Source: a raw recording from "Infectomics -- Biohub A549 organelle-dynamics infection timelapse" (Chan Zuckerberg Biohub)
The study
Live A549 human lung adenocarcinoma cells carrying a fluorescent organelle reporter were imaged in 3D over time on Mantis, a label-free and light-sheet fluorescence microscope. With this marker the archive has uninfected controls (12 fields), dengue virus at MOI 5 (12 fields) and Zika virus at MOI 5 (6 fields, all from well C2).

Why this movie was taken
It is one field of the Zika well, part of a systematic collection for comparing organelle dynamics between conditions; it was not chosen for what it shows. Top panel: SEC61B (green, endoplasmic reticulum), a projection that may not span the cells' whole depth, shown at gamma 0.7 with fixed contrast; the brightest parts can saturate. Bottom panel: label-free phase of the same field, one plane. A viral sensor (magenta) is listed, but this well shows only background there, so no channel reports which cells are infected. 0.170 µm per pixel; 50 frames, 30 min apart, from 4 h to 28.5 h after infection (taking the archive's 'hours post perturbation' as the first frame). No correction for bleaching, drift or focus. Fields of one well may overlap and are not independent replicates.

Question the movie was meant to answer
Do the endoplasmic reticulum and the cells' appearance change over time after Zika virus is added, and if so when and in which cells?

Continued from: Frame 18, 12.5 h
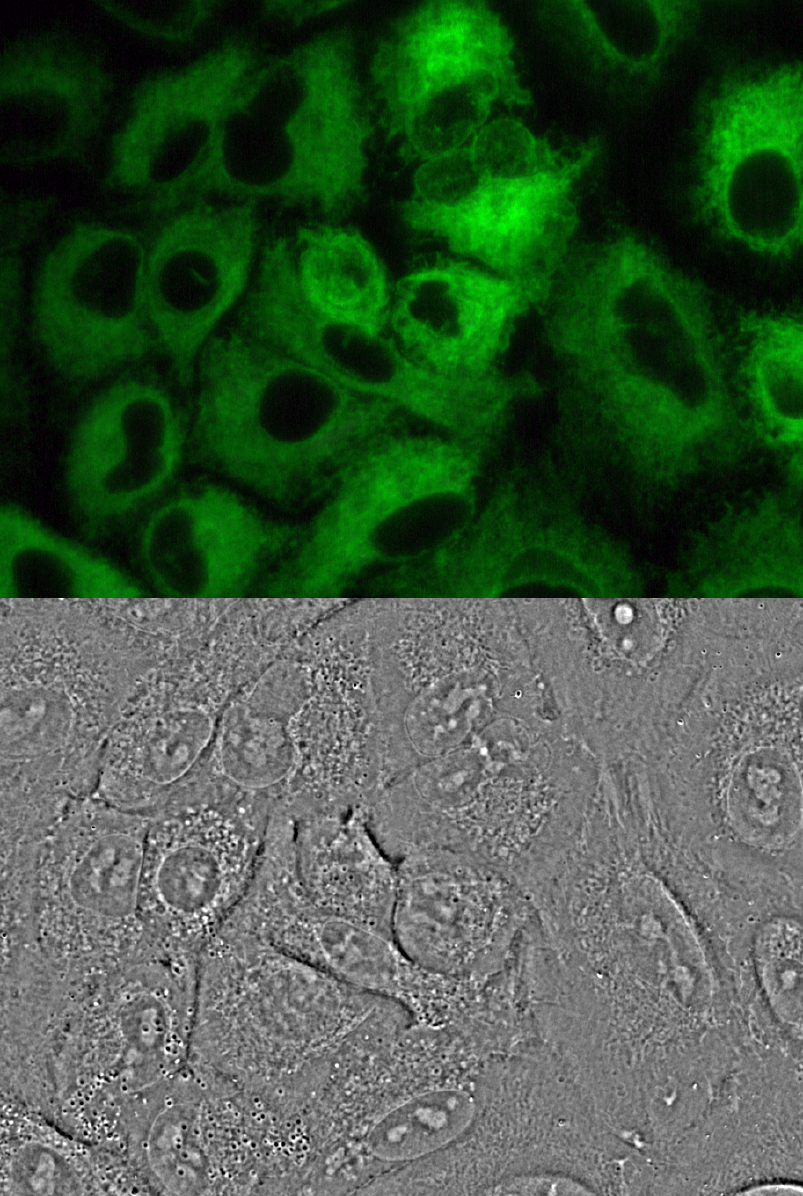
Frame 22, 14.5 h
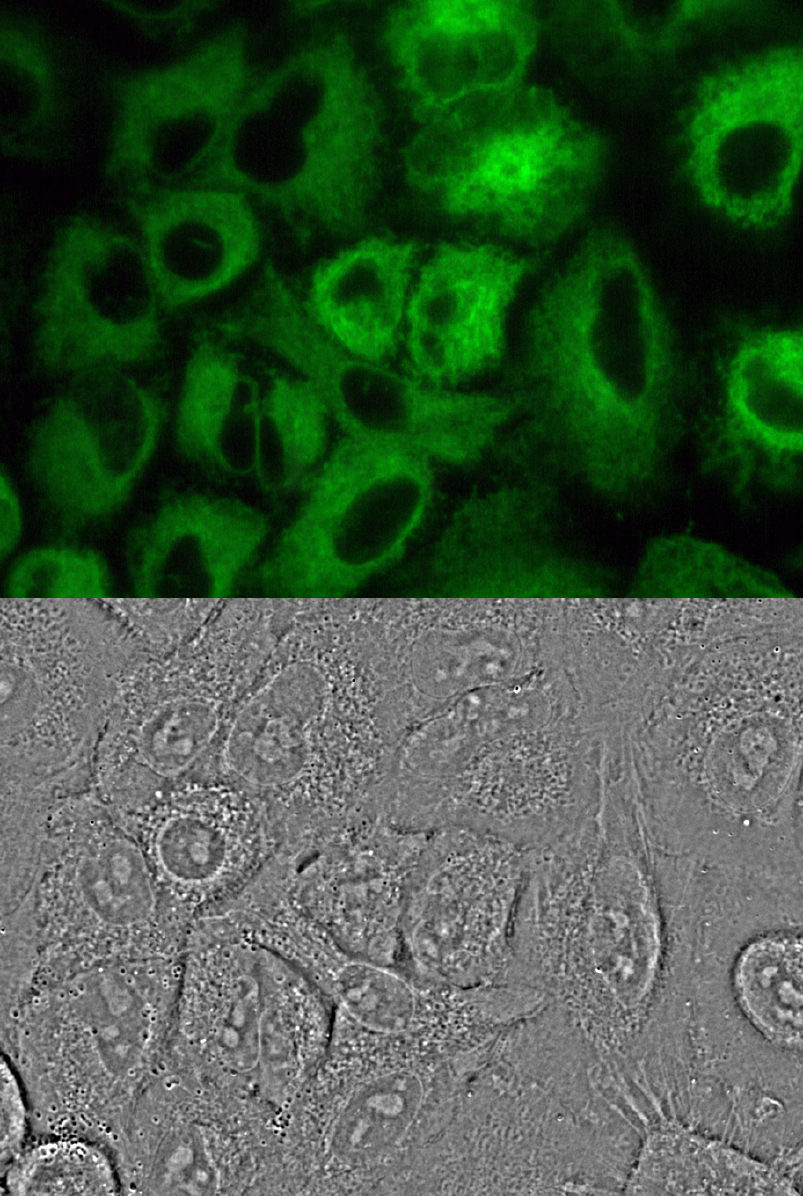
The broad cell in the lower middle of the cluster enters and passes through mitosis. Still spread around an ER-lined nucleus at 12.5 h, by 13.0 h it is a refractile sphere with SEC61B around a small central clear zone. By 13.5 h a furrow separates two halves that already hold ER-lined nuclei, and by 14.5 h they have flattened and regained nucleoli. Their nuclei lie along the shared boundary with ER mainly on the outer sides, supporting division as the source of the mirrored ER noted earlier. Whether the last bridge between them is cut cannot be seen. A cell at the lower left edge probably also divides: it rounds by 13.5 h and gives two rounded bodies by 14.0 h.

The paired compartments in the large upper cell's lower daughter become one oval outline from 13.0 h, so a single lobed nucleus is now likelier than two nuclei. Its dense juxtanuclear ER, in place since the division, persists around a small ER-poor centre, perhaps the centrosome–Golgi region; an early viral cluster cannot be excluded. At the lower right, a flat cell retracts by 14.5 h, leaving retraction fibres, as a cell rounding for mitosis would, though its nucleus is not in view. No Zika effect is established.

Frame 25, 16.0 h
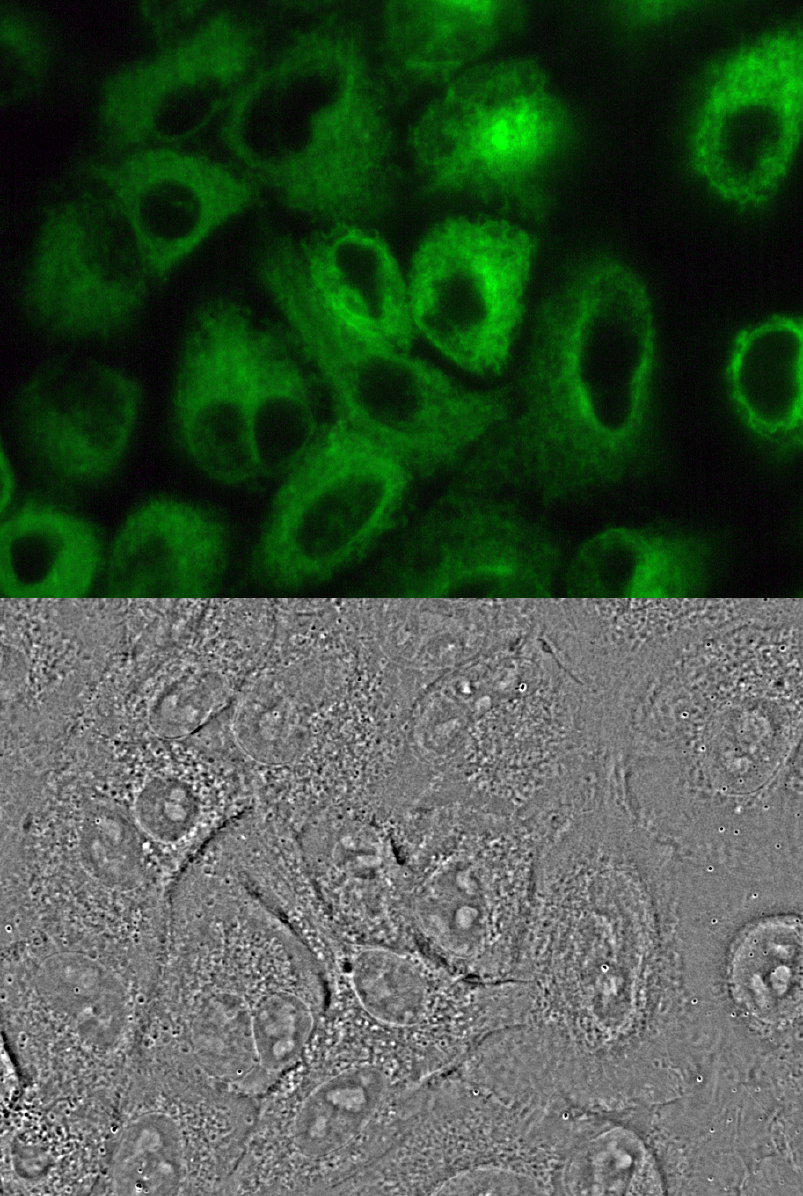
The cell in the lower middle probably has not finished cytokinesis. At 14.5 h its two nuclei still lay in separate ER territories on either side of a boundary. From 15.0 h the nuclei round up side by side under one continuous SEC61B mass, and by 16.0 h the boundary outside the nuclei is gone and phase suggests one shared outline. This fits furrow regression and a binucleate cell; tightly apposed or overlapping daughters remain possible.

Interphase recovery is clearer elsewhere: the rounded pair at the lower left flattens, with an ER-lined nucleus in one, supporting division. The bright central right daughter's several nuclear compartments become a lobed outline by 15.5 h, then a single clear zone. The retracted lower-right cell spreads again within an hour and shows an intact nucleus and nucleoli, so it was not dying; a division partly outside the field would fit.

The dense ER in the large upper cell's lower daughter keeps its small ER-poor centre until 15.5 h but fills in at 16.0 h, as flat neighbours lose peripheral ER and right-hand cells narrow to perinuclear ER. A higher section is likelier than collapse or viral clustering; no Zika effect is established.

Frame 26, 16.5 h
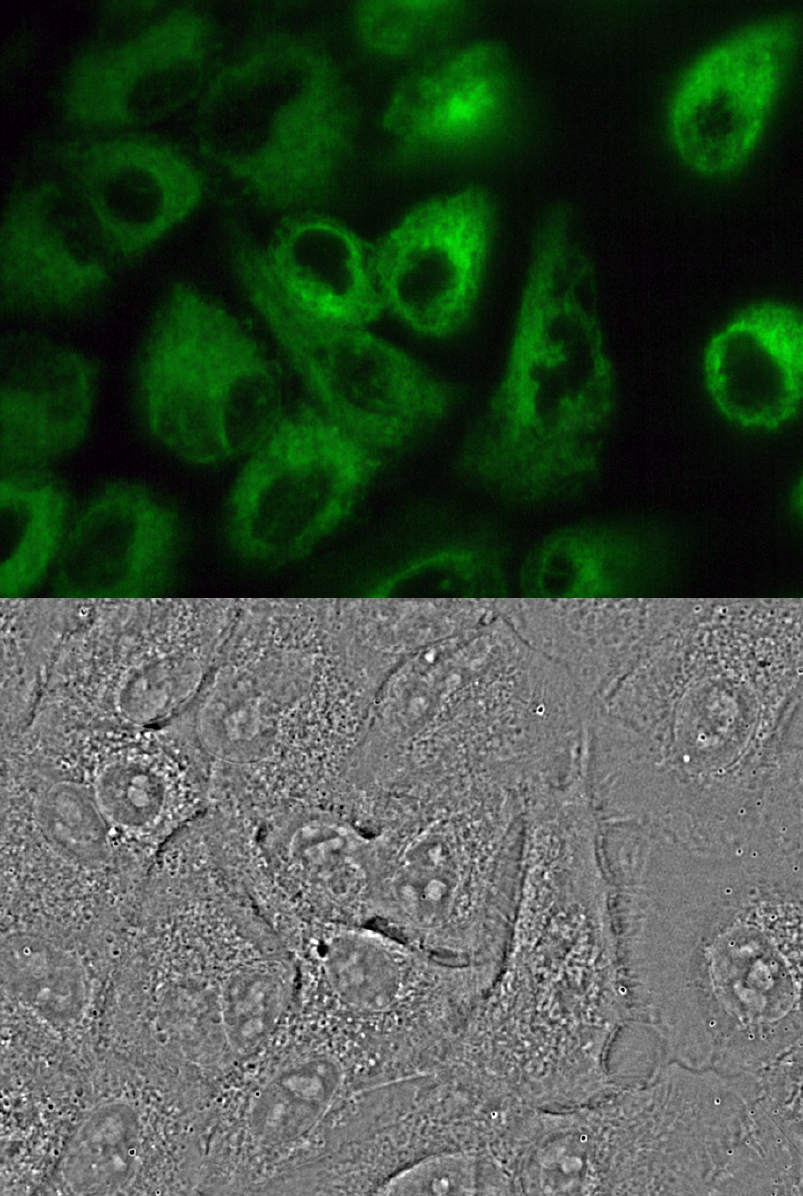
The broad cell right of the cluster probably enters mitosis. At 16.0 h it is still spread around a long, smooth, ER-lined nucleus with nucleoli. By 16.5 h it has contracted into a tall wedge, leaving retraction fibres along its free edge. Its nuclear outline and nucleoli are no longer recognisable, and ragged strands of SEC61B-bearing ER enclose irregular ER-free patches. This resembles the large upper cell at 11.0 h and fits nuclear envelope breakdown in prometaphase, with cortical actomyosin probably driving the retraction. Chromosomes are not resolved, so viral injury or early death must stay open until it divides.

The probable binucleate cell keeps two nucleolus-bearing nuclei in phase, although one fades from the SEC61B section. The oval cell's inner envelope fold is no longer distinct; its ER now looks denser along one side of the nucleus, perhaps because the nucleus is cut at another level. Most cells shift together, which is field drift rather than migration. No Zika effect is established.

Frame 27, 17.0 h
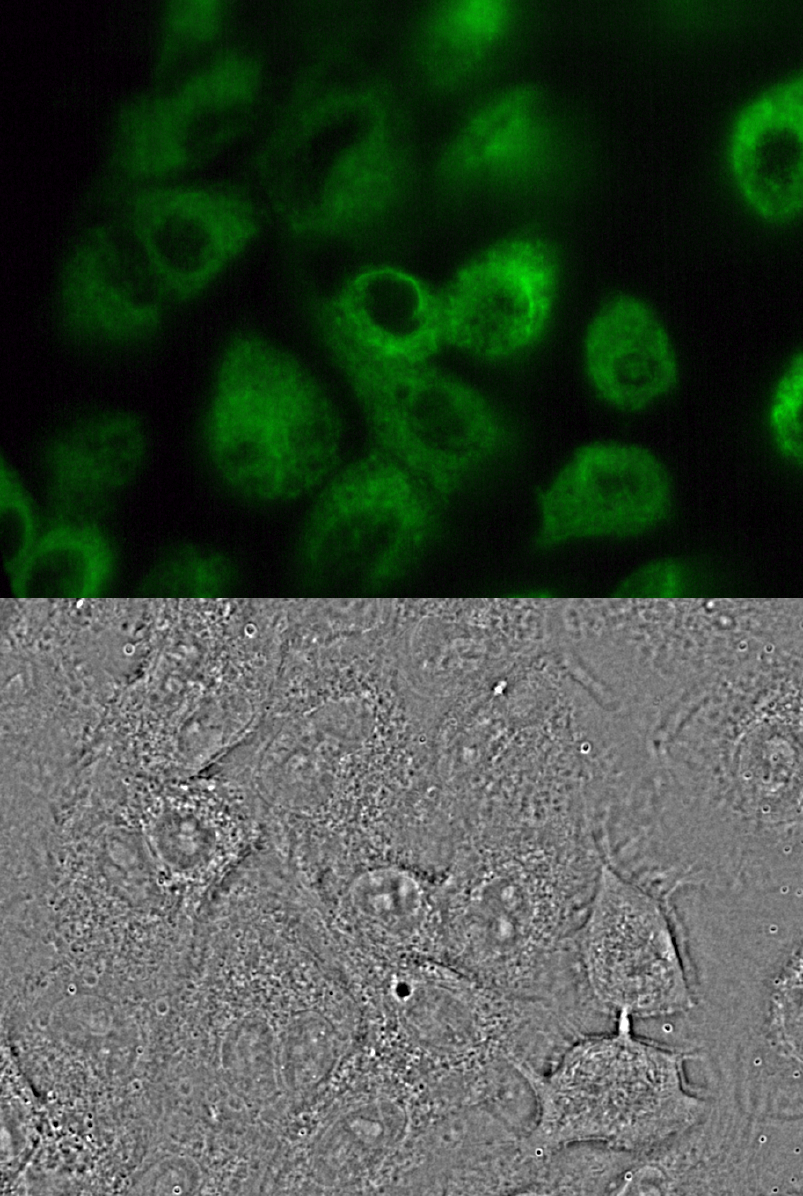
The broad cell right of the cluster was in mitosis, so its raggedness at 16.5 h was nuclear envelope breakdown, not viral injury. In at most half an hour it has separated its chromosomes and cleaved: phase shows two contracted daughters joined by a thin, refractile intercellular bridge and still tethered by retraction fibres. An actomyosin ring probably constricted the cell down to this bridge; abscission is not yet evident. SEC61B fills both daughters. In the upper one it surrounds a small ER-poor ring with some signal at its centre, perhaps a ring-shaped chromosome mass or a small re-forming nucleus in telophase. The lower daughter's clear zone is vaguer.

The probable binucleate cell keeps two nuclei side by side in phase, although the SEC61B section now passes mostly through ER above them. Other cells lose peripheral ER and nuclear sharpness together during a large field drift, fitting a shifted section rather than ER collapse. No Zika effect is established.

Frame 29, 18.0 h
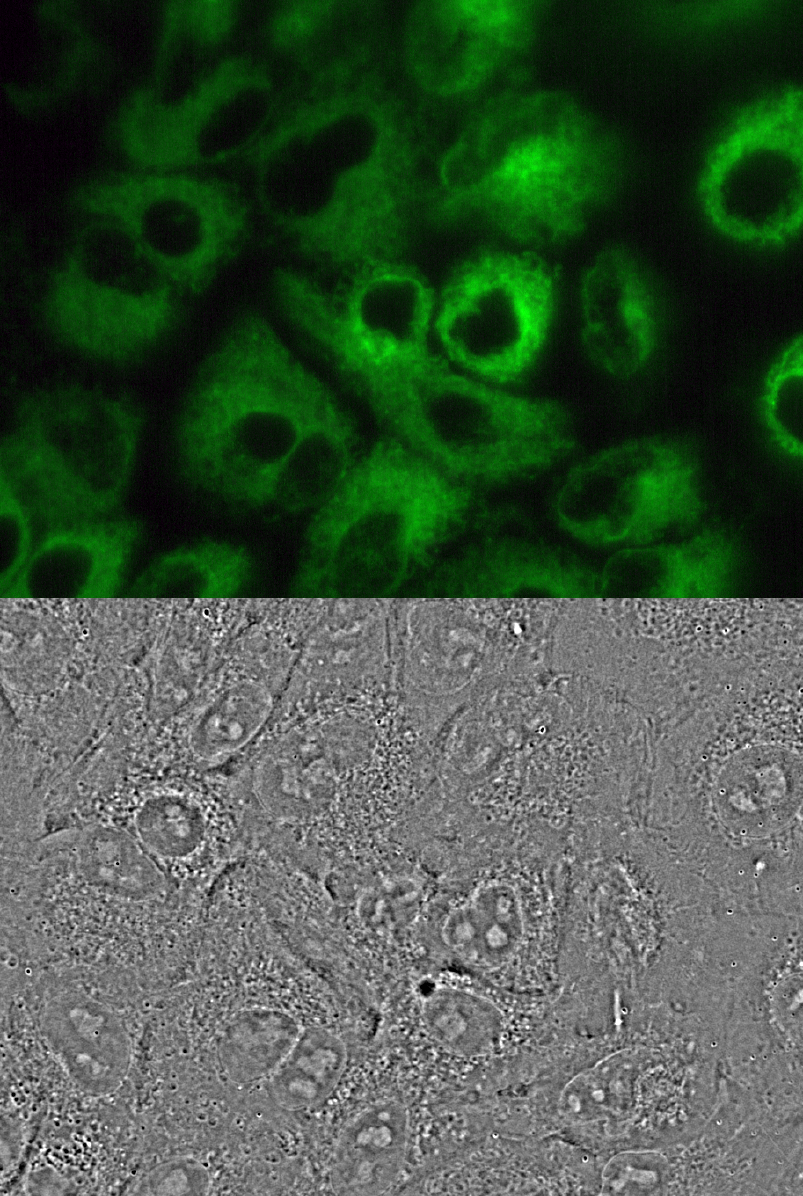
The two daughters right of the cluster leave mitosis and return to interphase. By 17.5 h they have flattened, probably re-adhering as cortical tension falls, and SEC61B lines their re-forming nuclei. Dense ER lies on the side away from the sister in both, the mirrored pattern of earlier divisions. By 18.0 h it lies along their free-edge sides, so the asymmetry is not fixed. The lower daughter has nucleoli; the upper one's envelope looks narrow and folded. A thin refractile streak remains between them, probably the stretched bridge or midbody, so abscission is not established.

The probable binucleate cell now shows two ER-lined nuclei with nucleoli within one continuous ER mass, which strengthens failed cytokinesis, though overlap is still possible.

Sharp nuclei and broader ER return together in neighbouring cells, supporting a shifted section at 17.0 h. The cell above the bright central daughter is the large upper cell's lower daughter, and it still carries the dense one-sided juxtanuclear ER it has had since leaving mitosis. An arrangement that old is more likely post-mitotic than newly viral; no Zika effect is established.

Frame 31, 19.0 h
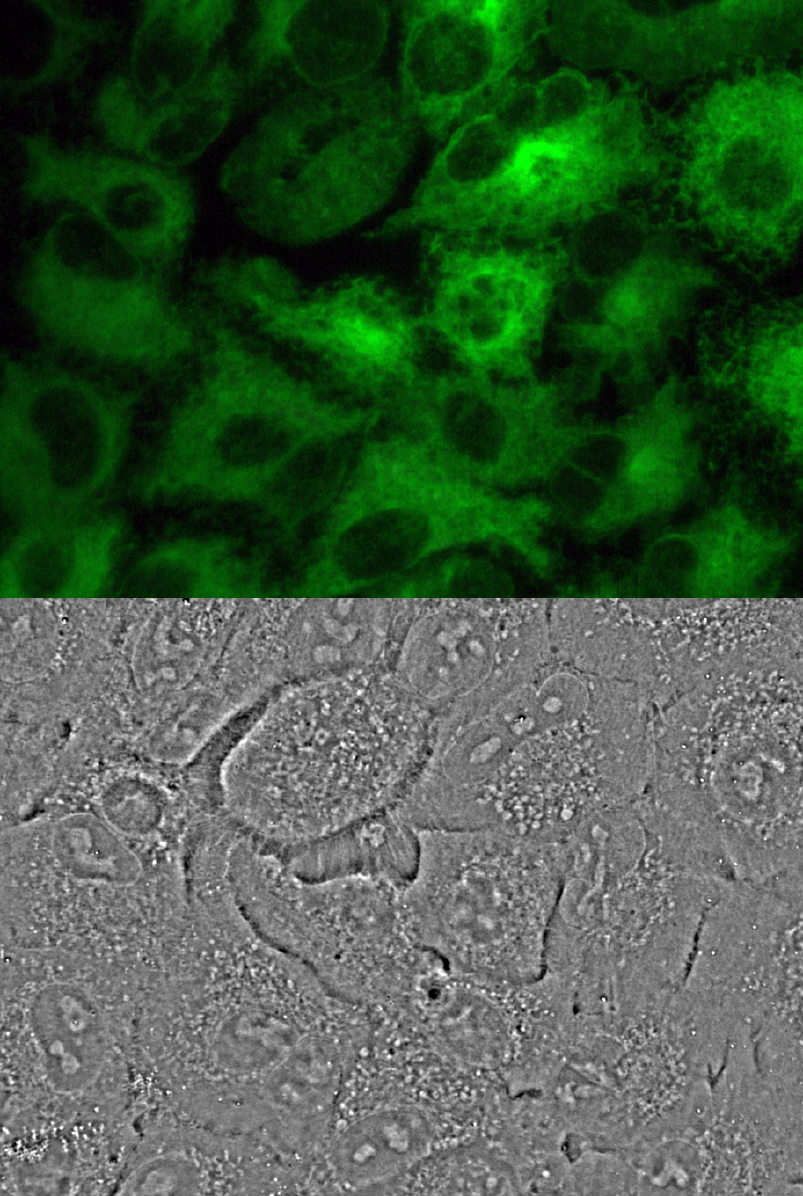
The upper-middle cell with the two-lobed nucleus probably enters mitosis. At 18.5 h it is still spread around an intact nucleus with nucleoli. By 19.0 h it has contracted into a smooth oval, leaving a striated fringe of retraction fibres across the gap beside it. Its nuclear outline is gone and SEC61B fills the body except for small irregular patches, fitting nuclear envelope breakdown, though chromosomes are not resolved and death is not excluded.

The two daughters right of the cluster have flattened into nuclei of several SEC61B-lined compartments. The lower one's small rings give way to larger compartments divided by a thin membrane, perhaps lobes or micronuclei after imperfect chromosome gathering. The streak between them disappears by 19.0 h, so abscission is possible.

The dense ER in the large upper cell's lower daughter, above the bright central daughter, is now a crescent around an ER-poor centre, with granules clustered there in phase. It has the same place and ER-poor centre as at 14.5 h, which favours a centrosome–Golgi region, though a viral cluster would also fit. Peripheral mesh appears in the flat right-hand cells as their nuclei blur, so a lower section is likelier than ER growth. No Zika effect is established.

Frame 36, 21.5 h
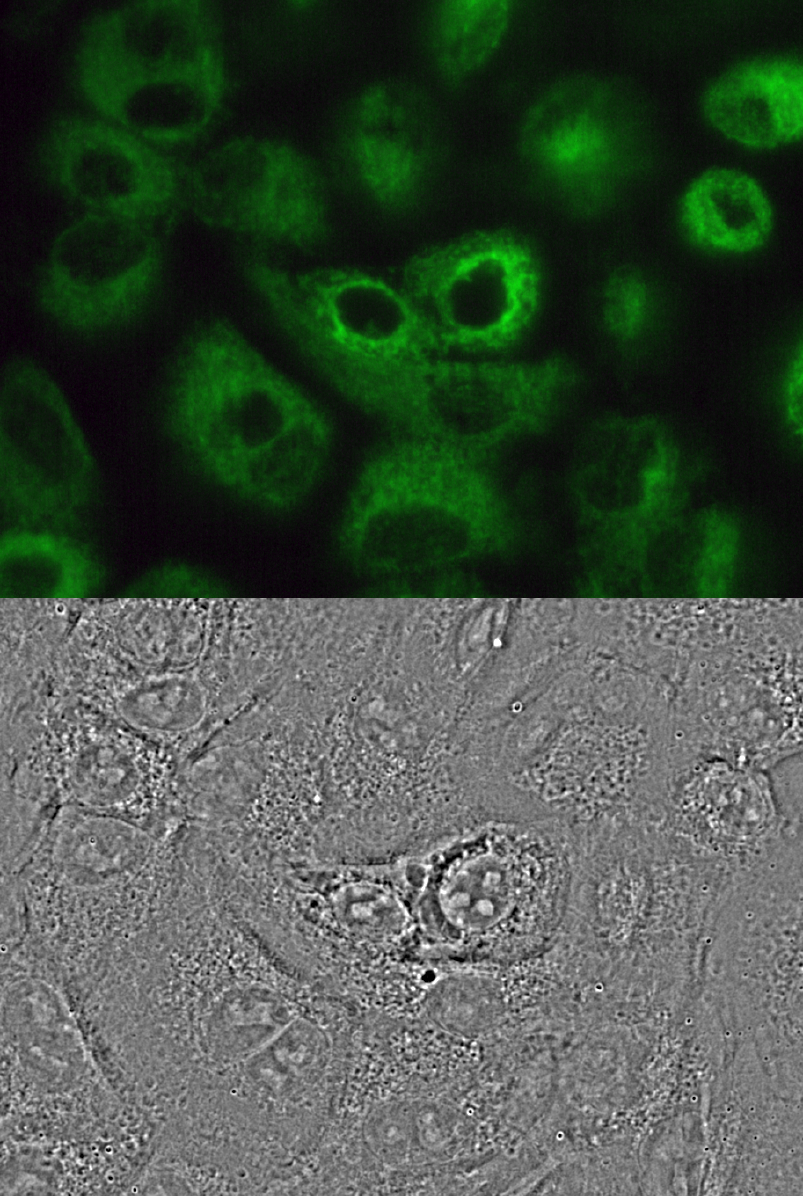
Two more cells divide, so many cells here still cycle at 21.5 h. The upper-middle cell, doubtful at 19.0 h, has cleaved into two blebbing daughters by 19.5 h; half an hour later both have flattened around re-forming nuclei, confirming mitosis over death. A right-hand cell then rounds into a refractile oval at 20.5 h, with smooth-edged ER around an irregular clear zone. By 21.0 h it has two daughters, and at 21.5 h the lower one is still rounded.

The two bright central daughters behave differently. From 20.0 h they draw in and thicken, opening gaps around themselves, yet keep ER-lined nuclei and nucleoli. This is not mitosis; crowding, motility or early viral stress could explain it. Dense perinuclear ER may just reflect their height, and no large ER vacuoles are clear.

The probable binucleate cell's nuclei abut along a straight line, either apposed envelopes or a cell boundary, so overlap is not excluded. Flat cells losing ER at 21.5 h remain spread in phase, fitting a higher section. No Zika effect is established.

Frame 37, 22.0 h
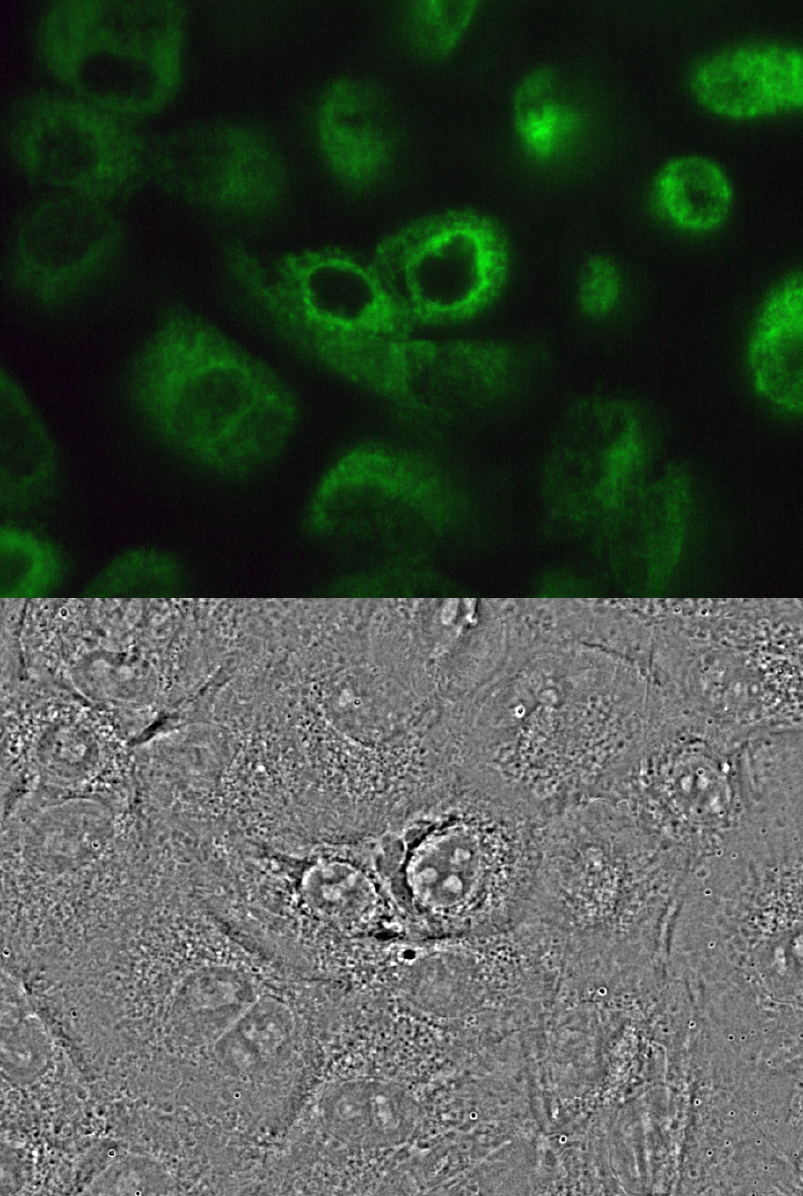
The recently divided right-hand cell is completing its return to interphase. Its lower daughter, still rounded at 21.5 h, now has bright nucleolus-like bodies in phase and a flatter, granular margin, so nucleoli are probably re-forming as it re-adheres. SEC61B still shows a compact disc around a shrunken clear zone, probably a cut through the cell's top.

The two bright central daughters stay contracted and apart from their neighbours, with prominent nucleoli and continuous ER around both nuclei. The notch in the right one's envelope persists, and a small, even patch of ER is just visible at the edge of the left one's nucleus. Half an hour without blebbing, fragmentation or vacuoles argues against rapid death, but not against slower viral stress.

Two cells on the right keep dense ER beside the nucleus, and both have carried it since they divided. In the large upper cell's lower daughter, blurred ER resolves into a cap with a dense spot near clustered granules; in the lower daughter of the later division, at the lower right, a dense band lies along the nucleus. Centrosome–Golgi crowding that formed at mitotic exit is the simpler reading, and viral clustering remains possible. Flat neighbours narrow to caps while remaining spread, so a higher section explains their ER loss. No Zika effect is established.

